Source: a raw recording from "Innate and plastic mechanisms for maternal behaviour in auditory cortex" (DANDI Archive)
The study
The authors image calcium in excitatory or inhibitory neurons of the auditory cortex of female mice while playing pure tones, pup distress calls and tempo-morphed calls. They ask how much of the cortex's sensitivity to pup calls is innate, and how experience with pups and oxytocin shape it.

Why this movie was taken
It is one of many recordings in the collection, made to measure sound responses across mice with different experience; it was not chosen for what it shows and may be uneventful. Mouse OXTHALO-10 (C57BL/6) is a virgin female, imaged in vivo 24 h after her first pup retrieval. Earlier, while she was co-housed with a mother and litter, slowed calls were played while her oxytocin neurons were inhibited with halorhodopsin. Here pure tones in half-octave steps are played; sound times are not stored. Single grey panel: two-photon imaging of synapsin-driven GCaMP6f in neurons, brighter as calcium rises with firing. The excerpt is raw frames 243-476 of 1450, about 0.26 s apart, 59 s in all; 3-frame running mean (0.8 s), light smoothing, fixed contrast, gamma 0.7. Motion and bleaching are uncorrected. Scale, depth and orientation are not given; brief events are blurred by the averaging.

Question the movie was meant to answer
Which neurons, if any, change in brightness during the tone session, when, and do they change separately or together?

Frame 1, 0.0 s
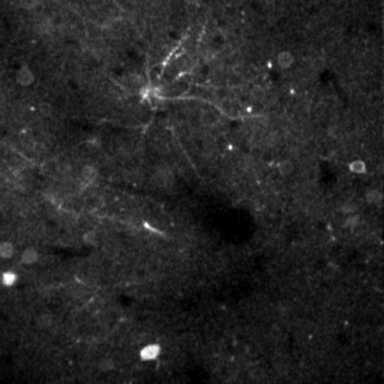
This is auditory cortex in an awake or anesthetised mouse (the state is not given), where excitatory and inhibitory neurons can both express synapsin-driven GCaMP6f. When a neuron fires, calcium enters through voltage-gated channels and the indicator brightens within tenths of a second, then fades over roughly a second. In other auditory cortex recordings, neurons prefer certain frequencies and often fire sparsely, so half-octave tones should recruit different subsets. Here they probe tuning after pup experience in a female whose oxytocin neurons were silenced during earlier call exposure.

At the start, most labelled somata are dim discs, consistent with low calcium, while one cell shows a brighter cytoplasmic ring around a dark nucleus. Two somata are nearly saturated; they could be firing, but high expression or chronically raised calcium would look the same in a single frame. One neuron radiates thin, partly beaded dendrites from a bright hub, perhaps a soma grazed by the focal plane or an apical trunk branching into its tuft. A short bright process lies apart from it, probably a dendrite crossing the plane. Sparse somata among many processes suggest a superficial layer. Dark, unlabelled gaps are probably blood vessels or their shadows. This baseline cannot yet separate activity from expression.

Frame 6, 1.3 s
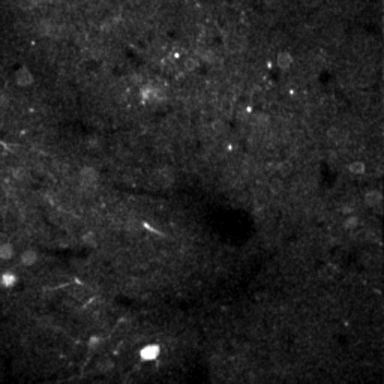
The radiating neuron is coming down from a calcium event. Its dendrites fade nearly together, mostly within 0.8 s, leaving a dim, patchy hub. This arbor-wide decay suggests that spikes or a dendritic calcium event had raised calcium throughout the cell, and that pumps and buffers are now clearing it while GCaMP6f unbinds. The ring-shaped soma loses more than half its signal over the same interval, so its brightness at the start was also at least partly activity. The dim somata, several bright puncta and the short process remain in view, which argues against a focus shift.

As that arbor fades, a small soma and its thin processes near the lower saturated cell light up from about 0.5 s, and the soma peaks at 1.0 s at about five times its starting level. Short neurite segments between the saturated somata brighten together with it, and a process at the left edge appears by 0.8 s. A point beside the fading beaded dendrites also lights up and stays bright, possibly local calcium in a bouton or spine. Some cells are therefore falling while others rise, rather than all following one time course. The left saturated soma also dims by about a fifth beside two steady neighbours, so at least part of its brightness was probably calcium. The lower one stays at the display ceiling, so its activity remains unreadable. Without sound times, tone-evoked and spontaneous firing cannot be separated.

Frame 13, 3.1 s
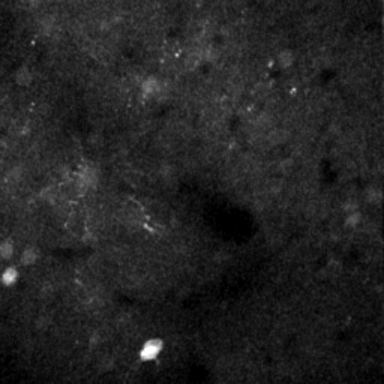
A second neuron fires as the earlier ones recover. The small soma near the lower saturated cell loses about half of its rise by 2.0 s and its thin processes fade, while the left-edge process fades too, consistent with calcium clearance after a brief burst. The ring-shaped soma decays smoothly to near background by 2.8 s, and the left saturated soma keeps dimming. By 2.6 s, thin branches light up around a previously dim soma at the left-centre. Several branches appear together while nearby somata and vessel gaps stay steady, so back-propagating spikes or a dendritic calcium event probably raised calcium across this arbor. Its turn comes after the first radiating neuron's, again favouring separate activation, though a tone trigger cannot be tested.

At 3.1 s the tissue itself moves: the saturated somata shift and smear together, and puncta double. Dimming of puncta and dim somata in that one frame is therefore not evidence of falling calcium, but the ring-shaped soma had already faded before it. The beaded extension on the short bright process may simply have entered the focal plane. The new arbor was also visible before this movement, so its activation is more secure.

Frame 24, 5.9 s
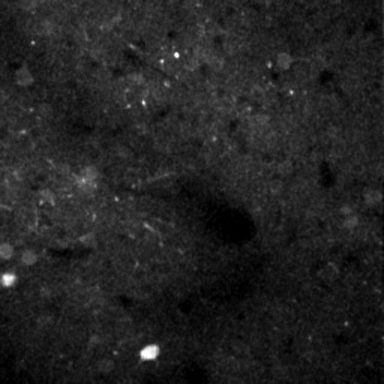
The left saturated soma probably fires here. It brightens from 3.1 s, nearly doubles by 4.4 s and then starts to decline, while its two dim neighbours hold roughly steady and the lower saturated soma does not follow. The tissue is slightly displaced during the rise, but it is back at its earlier position by 5.1 s, and the soma is then still about half as bright again as just before the movement. A simple return to the same plane would not do that, so a calcium rise is likely.

The left-centre arbor keeps its branches through about 4.1 s and is a dim hub by 4.6 s, a decay that fits calcium clearance, although movement blurs its timing. Its soma brightens more slowly and is about twice its resting level near 5.4 s. Calcium could be rising in the cell body, or a more central section could be in view.

As the view sharpens from 4.9 s, different neurite fragments and puncta appear across the field. A thin dark channel, probably a vessel, also shows beside the large shadow, and the lower saturated soma goes from two lobes to one compact body, so part of this is a change of section. The upper-right soma gains a visible process without clearly brightening.

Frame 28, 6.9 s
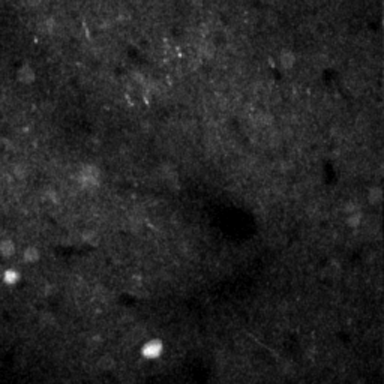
The cortex shifts again, and no neuron shows a convincing calcium transient. The tissue holds nearly still until 6.1 s. By 6.4 s labelled somata and dark, unlabelled gaps move together, drift partly back at 6.7 s, then shift again. Calcium cannot displace vessels. This irregular jump after a quiet stretch probably reflects body movement rather than steady cardiac pulsing, though behaviour was not recorded.

The dendrite fragments left of the large shadow fade together, but the thin dark channel beside that shadow also weakens, so they have probably left the focal plane rather than cleared calcium. Puncta split or streak because the averaging mixes displaced frames. The left-centre hub loses its sharp central point yet keeps a diffuse glow, and the lower saturated soma becomes a larger oblique oval, both consistent with a new optical section. A thin, straight neurite emerges below and to the right of the shadow by 6.9 s. It could be active, but its arrival during movement makes new sectioning more likely.

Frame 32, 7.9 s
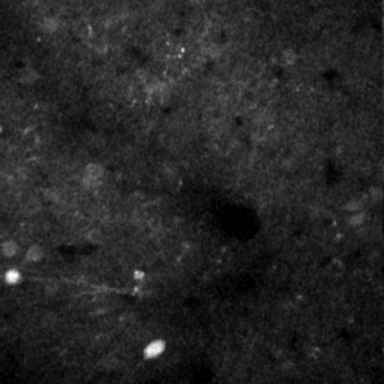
A neurite network between the two saturated somata probably gains calcium here, the best candidate among the thin processes since the tissue began shifting. A small bright cluster and a second point just below it appear faintly at 7.2 s, then strengthen together through 7.9 s, as a thin, branching process extending from them toward the left-edge saturated soma becomes visible. The two dim somata nearby and the elongated vessel gap beside them keep nearly the same brightness and shape through 7.7 s, which favours local activity in one cell's dendrites or axon. The averaging would make even an abrupt onset look gradual. Whether the process belongs to the saturated soma is unclear.

Focus drift remains a rival explanation, because the tissue keeps sliding throughout: the straight neurite below the large shadow is lost by 7.7 s, the fragment left of the shadow fades by 7.9 s, and the lower saturated soma narrows. A coming decay without tissue movement would support firing. No other neuron convincingly joins in, so nothing suggests a population response.

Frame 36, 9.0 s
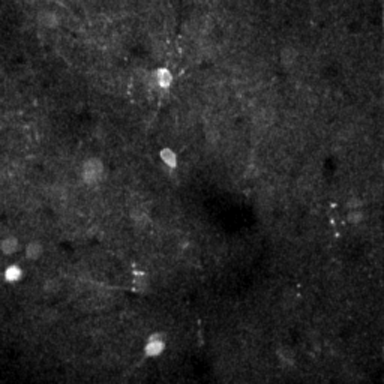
The cortex probably moves in depth again, bringing the cell bodies of two neurons into view rather than revealing two that fire together. From 8.2 s the radiating neuron's branches reappear around its hub and become a sharp continuous process by 8.7 s. At 9.0 s a soma with a bright cytoplasmic rim and dark nucleus sits at that hub, favouring my earlier idea of a soma close to the focal plane. The second soma emerges more simply: a faint oval at 8.2 to 8.7 s becomes sharp and bright, slightly displaced. Puncta double and the lower saturated soma gains an offset ghost in the same frame, as averaging across a jump would produce. Either neuron could also be firing, but this frame cannot show it.

The network between the saturated somata fades from 8.4 s as the nearby vessel gap weakens, so my "best candidate" for firing now looks more like focus drift.

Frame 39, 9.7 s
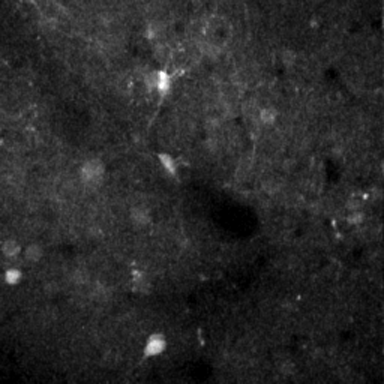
The cortex probably carries these two neurons through the imaging plane again, so their brightening is not secure evidence of shared firing. By 9.2 s the radiating neuron's dark nucleus is filled in and a dimmer soma stands out beside it. GCaMP6f is normally kept out of the nucleus, so a section through the cytoplasm, or averaging of displaced sections, explains this better than calcium alone. Both somata stay bright at 9.5 s. By 9.7 s the radiating neuron is a narrow body with sharp dendrites, and the second a wedge with fine branches, as expected near the edge of each cell. A real calcium rise could still be superimposed.

Elsewhere, a dim soma and a straight neurite to their right sharpen by 9.7 s, and a faint ring-shaped soma appears above, while many doubled puncta become single. These neurons probably entered focus together as the tissue settled, so their timing says nothing about tone-driven coordination.

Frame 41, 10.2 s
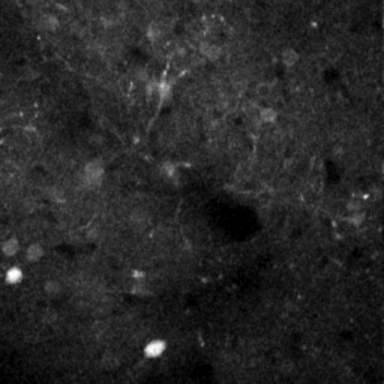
The cortex probably settles back toward its earlier depth, carrying the cell bodies of the two neurons out of the imaging plane. By 10.0 s the radiating neuron's bright body is a diffuse hub and the second neuron's wedge a faint patch, yet the branches of both remain visible, and one above the radiating neuron becomes clearer by 10.2 s. Calcium clearance would not usually remove somatic signal this abruptly while sparing fine dendrites, whose transients are often as fast or faster. The lower saturated soma also collapses into one compact oval, and the vessel gap beside the two dim somata sharpens. Some calcium decay could still be superimposed.

As that gap returns, a fine process reappears beside the bright cluster between the saturated somata, further weakening my 7.9 s suggestion that this network fired. The left saturated soma brightens, but refocusing could explain that too. No neuron shows a separable calcium transient.

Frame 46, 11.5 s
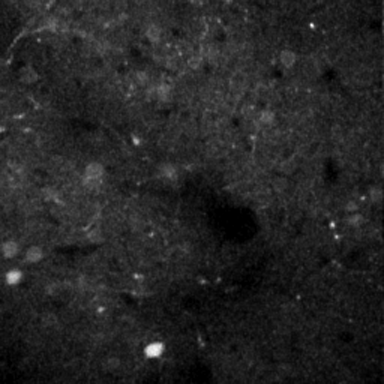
The cortex probably keeps drifting slowly in depth, but the left saturated soma may also be clearing calcium. It dims stepwise from about 10.8 s to 11.5 s while the two dim somata and vessel gap beside it change little, and it keeps a compact shape. Recovery after firing would fit, so the brightening I put down to refocusing at 10.2 s may have been partly calcium. A slightly off-centre section remains possible, because nearby fine processes still change. The lower saturated soma does not fade with it.

The radiating neuron's branches fade by 10.8 s and its hub nearly vanishes by 11.5 s. Near the upper left, a long arching neurite emerges from 11.0 s and strengthens along its length. Firing could do this, but a dim soma and small unlabelled gaps also sharpen around it, favouring new sectioning. A punctum between the saturated somata appears at 11.3 s, either a bouton or a neurite crossing the plane. No coordinated response is evident.

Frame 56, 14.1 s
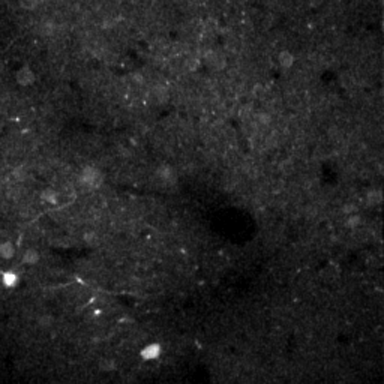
The left saturated soma is now the best candidate for a calcium rise. It stays low through 12.3 s, brightens by 12.8 s and is much brighter by 14.1 s, while its two dim neighbours hold steady and the lower saturated soma shows no matching rise. A climb over more than a second would suit repeated firing better than one brief burst. However, the soma also gains short projections and a thin process toward a dim neighbour, so a more central section could contribute.

The neurites between the saturated somata brighten earlier: one punctum jumps by 12.0 s, then short oblique segments and a branching process sharpen and persist. This order argues against one spike burst lighting both soma and neurites, and progressive sectioning may explain much of it. Slow tissue drift continues, as the arching neurite and the paired puncta right of the large shadow fade while a long neurite emerges above the dim somata. No population-wide response is evident.

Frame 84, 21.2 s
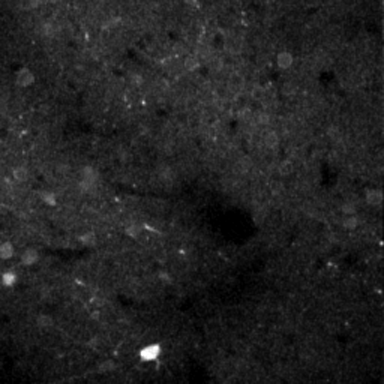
The lower saturated soma probably fires at the end of this interval, as the left one winds down from its rise at 14.1 s. The lower soma dims slowly until 20.2 s, then nearly doubles within about a second, and fine processes near it brighten too. The tissue around it is unchanged, so a better-centred section is a poor explanation. The left soma falls to less than half its peak by 21.2 s beside two nearly constant neighbours. Its signal takes about 4 s to halve, whereas GCaMP6f in virally labelled visual cortex halves in about 0.35 s after the last response peak [PMC4177405], so tapering repeated firing, or slow calcium handling, fits better than one burst.

Other neurites follow their own courses. Branches around the left-centre soma light up near 15.4 s and fade within about a second and a half, much as they did at 2.6 s. Between the saturated somata the lowest punctum fades by 16.4 s while the oblique segments strengthen together, peak near 17.4 s and decay over about 3 s. The short process left of the large shadow rises with them, and a longer thin process leading to it shows by 18.2 s. These onsets come before the small tissue shift near 17.7 s, which favours calcium, though that shift blurs the later shapes. Nothing suggests a population response.

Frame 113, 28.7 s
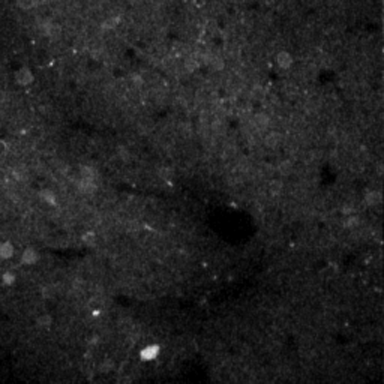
Both saturated somata are clearing calcium, at different stages. The lower one peaks near 21.5 s and then declines steadily, losing over a third of its brightness by 28.7 s, so the rise seen at 21.2 s was a real event with an abrupt start and a slow tail. The left one, already below half its peak, holds level through 22.5 s and then fades until it is only about as bright as its two steady neighbours at 28.7 s. High expression alone therefore does not explain its earlier brightness. A short process shows below it from 23.8 to 26.1 s and then goes, so an off-centre section could add a little to the fall. Such slow tails could mean firing that dies away gradually, or an indicator-loaded cell that clears calcium slowly.

Thin branches reappear around the left-centre soma at 26.1 s, are clearest near 26.6 s and are mostly gone by 27.6 s. They follow the same paths as the branches at 2.6 and 15.9 s, and the dim somata and vessel gap nearby do not change, so a repeated dendritic calcium event is likely, although the soma hardly brightens.

Between the saturated somata, a punctum brightens about sixfold between 27.1 and 28.7 s, at the place where one flashed at 12.0 s. It is probably an active bouton or a neurite crossing the plane, though structures this small are the most sensitive to tissue movement. No population response is evident.

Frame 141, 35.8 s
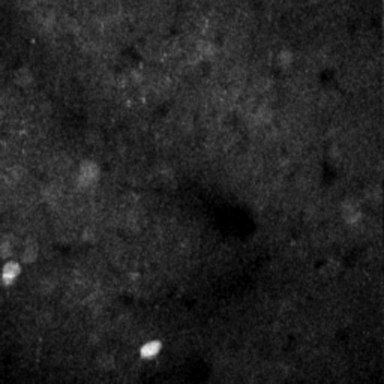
The two saturated somata fire in turn, the lower one first. The lower soma nearly doubles between 30.7 and 31.5 s, with faint thin processes beside it, and then declines slowly, repeating the abrupt rise and slow fall that began at 20.5 s. The left soma stays as dim as its neighbours until 32.3 s, then climbs about fivefold by 33.8 s and gains short projections. The neighbours and the vessel gap stay the same through both rises, so a depth shift cannot easily explain either, and this is the clearest rise of the left soma so far.

As the left soma climbs, branches light up around the left-centre soma, on different paths from those at 26 s, and the oblique neurite segments between the saturated somata brighten too. The neurites peak near 33.5 s and are mostly gone by 34.8 s, while the left soma stays bright. Several processes were therefore active within about a second of that soma, by shared input or by chance. Beaded branches at the radiating neuron's site flicker on at 30.2 to 31.2 s, before any of this, so they do not share its timing.

By 35.8 s the tissue moves: the left soma doubles its outline and the vessel gap blurs, so the left-centre soma's late brightening is not a secure calcium change.

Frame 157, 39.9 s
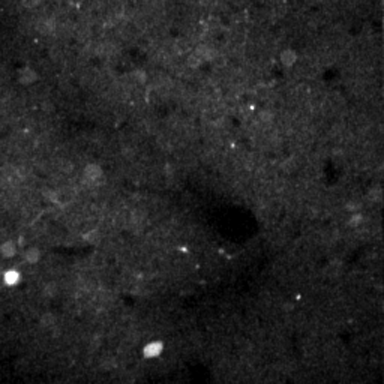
The left saturated soma probably enters another spell of firing. Once the tissue settles at 36.6 s it is only moderately bright and changes little through 37.9 s, but it is near saturation by 38.7 s and stays there, while its two dim neighbours hold steady and the lower saturated soma shows no matching rise. Sustained saturation suits repeated spikes better than one burst. It also becomes rounder and fuller, so a more central section may contribute.

Several puncta around the large shadow, faint or absent at 37.9 s, are bright by 38.7 s and mostly persist. Shared timing could mean boutons or neurites of active cells, but new branches below the left-centre soma and a short process between the dim neighbours emerge too, while beaded neurites near the top fade, which favours a depth shift. A long neurite between the saturated somata flares at 38.7 s and is gone by 39.2 s, as the view shifts slightly; it could be a brief calcium event or a passing section.

The left-centre soma is dim again by 36.6 s, supporting movement behind its earlier brightening. No population response is evident.

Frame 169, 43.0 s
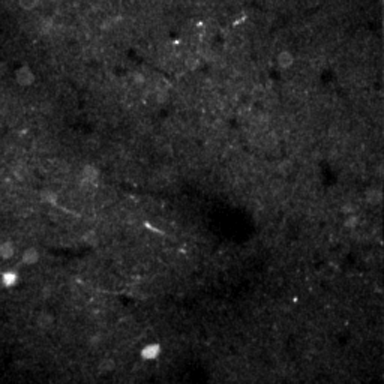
The left saturated soma sustains its spell of firing for nearly 4 s and then begins to come down. It stays at its ceiling until about 41.7 s while its two dim neighbours and the lower saturated soma hold nearly steady, and it loses about a quarter of its brightness by 43.0 s. It also becomes less uniform, with short projections, so early calcium clearance and an off-centre section may both contribute.

Near the top, beaded branches at the radiating neuron's site light up from 40.7 s and are clearest at 41.0 to 41.2 s, with several thin branches converging on the hub, then mostly fade by 42.2 s, leaving a few puncta and a short segment. The branches share one onset and one decay, and the dim somata around them keep their pattern, so a calcium event in that neuron is likely. Two puncta above the large shadow fade as it appears and the vessel gap beside the dim somata breaks up by 41.5 s, so a small depth shift may still decide which branches show. At the same time the diffuse glow between cells peaks, several percent above its level at 37.9 s across most of the field, while the interior of the large shadow barely changes. Many unresolved axons and dendrites may be active together then, though movement could contribute.

Left of the large shadow, a process appears by 41.5 s, doubles at 42.0 s and sharpens by 43.0 s, with no clear decay to mark it as firing. No group of somata rises together.

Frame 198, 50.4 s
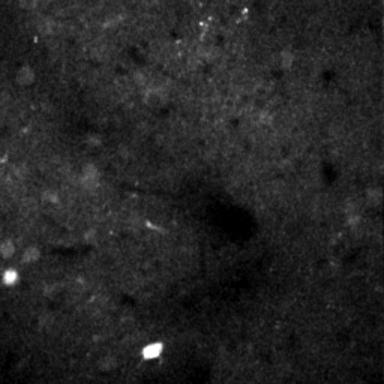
Several neurons fire in turn. The radiating neuron comes first: its hub and the same long side branch that was lit at the start of the movie reappear at 43.8 s, and its upper beaded branches show by 45.8 s as the hub slowly fades. The return of the same branch without a matching change in the tissue around it makes this a probable second calcium event in that cell, perhaps followed by a third, although small shifts may decide which branches are in focus.

The lower saturated soma then more than doubles between 45.6 and 47.1 s and stays bright through 50.4 s, falling only slightly. Thin processes light up beside and below it with the rise, probably its own dendrites. The short process left of the large shadow weakens and returns then too, so refocusing may add a little, but that process was equally sharp at 43.0 s when the soma was only moderately bright. Two thin branches beside the left-centre soma light up at the same moment and are mostly gone by 48.4 s, one of them on the path seen at 2.6, 15.9 and 26.6 s, so more than one cell may be active within about a second.

The left soma declines until 47.6 s beside steady neighbours, supporting the clearance suspected at 43.0 s, then rises about two and a half times by 50.2 s. The two saturated cells are eventually bright together, but their rises begin about two seconds apart, favouring separate activity.

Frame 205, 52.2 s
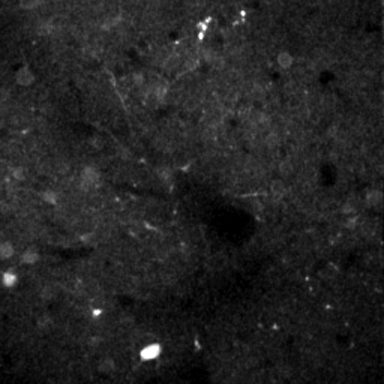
The radiating neuron probably has another calcium event. Two thin, partly beaded branches converging on its dim hub appear faintly at 50.7 s, are clearest at 50.9 to 51.2 s, and mostly fade by 52.2 s. They lie at the site of the branches lit around 41 and 46 s, and the dim somata and gaps around them do not change, which favours spikes or a dendritic event over a new section. The puncta at their upper end stay bright, so they may belong to other structures or clear calcium more slowly.

Between the saturated somata, a punctum rises from almost nothing at 50.7 s to its peak near 52.0 s, at the spot that flashed at 12.0 and 28.7 s. A bouton or a crossing neurite that is active repeatedly would do this. Puncta right of the lower soma, straight neurites around the large shadow and a sharper upper-right soma also appear, so some new sectioning accompanies it.

The left saturated soma dims from about 50.9 s beside steady neighbours, losing over a third of its signal by 52.2 s, consistent with clearance, though its changing outline allows an off-centre section. The lower one stays near its ceiling, so the two still change separately.

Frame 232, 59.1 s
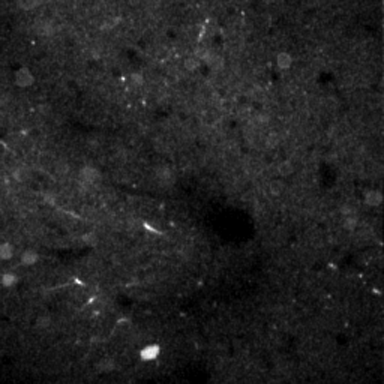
Both saturated somata wind down, while neurites between them become active. The left soma falls from 52.2 s to less than half that brightness by 59.1 s, beside two steady neighbours, which suits tapering spikes and calcium clearance. The lower soma also declines throughout, by about a quarter, partly hidden because it starts at the display ceiling. Each continues a decline that followed its own separate rise.

The bright punctum between them fades to less than half by 54.5 s, then the tissue shifts slightly around 55.8 s. After it settles, the oblique neurite segments brighten together from 56.8 s and peak near 58.6 s, and the short process left of the large shadow climbs with them from about 57.6 s. These are the segments that lit up at about 1, 13 to 17 and 33.5 s, again sharing one onset. The dim somata and vessel gaps look nearly unchanged, so a repeated calcium event in one cell's processes is likely, although a small depth shift could add to it. The left soma dims meanwhile, weakening the link to these neurites suggested at 33.5 s.

The puncta near the top fade, mostly after 56.8 s, by clearance or defocus. No group of somata rises together, and tone-evoked firing cannot be tested.

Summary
Auditory cortex neurons admit calcium when they spike, and GCaMP6f reports it before pumps and buffers clear it. Here a few cells and processes are active repeatedly while most labelled somata stay steady.

The lower saturated soma shows three clear events, starting near 20.5, 30.7 and 45.8 s. Each roughly doubles it within about a second and then fades over many seconds. The left saturated soma rises from 3.1, about 12.3, 32.3, 38 and 47.8 s; the second coincides with tissue returning from a displacement and is less secure. It sinks to its neighbours' level by 28.7 s, and those neighbours stay steady.

The radiating neuron's arbor was bright at 0.0 s and mostly faded within 0.8 s. Branches at its site probably light again near 41, 43.8, 46 and 51 s. A ring-shaped soma faded over the first 2.8 s and a small soma near the lower cell flashed, peaking at 1.0 s. One set of branches at the left-centre lit near 2.8, 15.9, 26.6 and 47.4 s.

The tissue moves most at 7 to 13 s, when other somata and neurites pass through focus, and more slightly at 3.1, 35.8 and 55.8 s. Apparent events at 8 to 10.5 s are insecure.

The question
The movie answers which and when, but not why. The lower soma's three rises, the left soma's rise at 32.3 to 33.8 s and the early decay of the radiating neuron and ring-shaped soma are the most secure, because the dim somata and vessel gaps around them keep their pattern. The repeated neurite events are likely, but thin processes are more easily lost or gained by a small depth change. Most other somata show no clear transient.

The two saturated somata change separately: their rises begin seconds apart and their time courses are essentially uncorrelated. Some events do fall within a second or so of each other, such as the left soma, neurites and left-centre branches near 33.5 s, and the lower soma and left-centre branches near 47 s. No group of somata rises together, but the diffuse glow between cells brightens by several percent across most of the field near 41 s, so unresolved neurites may share activity. Without sound times, tone responses, tuning and effects of pup experience cannot be tested.

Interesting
1. Both saturated somata take roughly 2 to 6 s to halve, against about 0.35 s for GCaMP6f in virally labelled visual cortex [PMC4177405]. Firing that tapers off would do this, as would a cell so loaded with indicator that it buffers and clears calcium slowly. The lower soma's repeated shape, abrupt rise and smooth fall, leans toward slow clearance. I am sure of the brightness changes, unsure of the cause. Cell-attached recording with a red structural marker would test this.

2. The same fine processes light up again and again: the radiating neuron's branches, one left-centre set, the paired segments between the saturated somata (about 1, 13 to 17, 33.5 and 58.6 s) and a nearby punctum (12, 28.7 and 52 s). I am moderately confident these are calcium events. Tracing their parent cells in motion-corrected two-colour volumes would decide.

3. The diffuse glow tends to recur about every 5 s here and in two of three other tone recordings, but not in a call recording. This might reflect tone spacing, but it could also be movement, brain state or chance, and I am weakly confident. Aligning it to the sound times would test it.

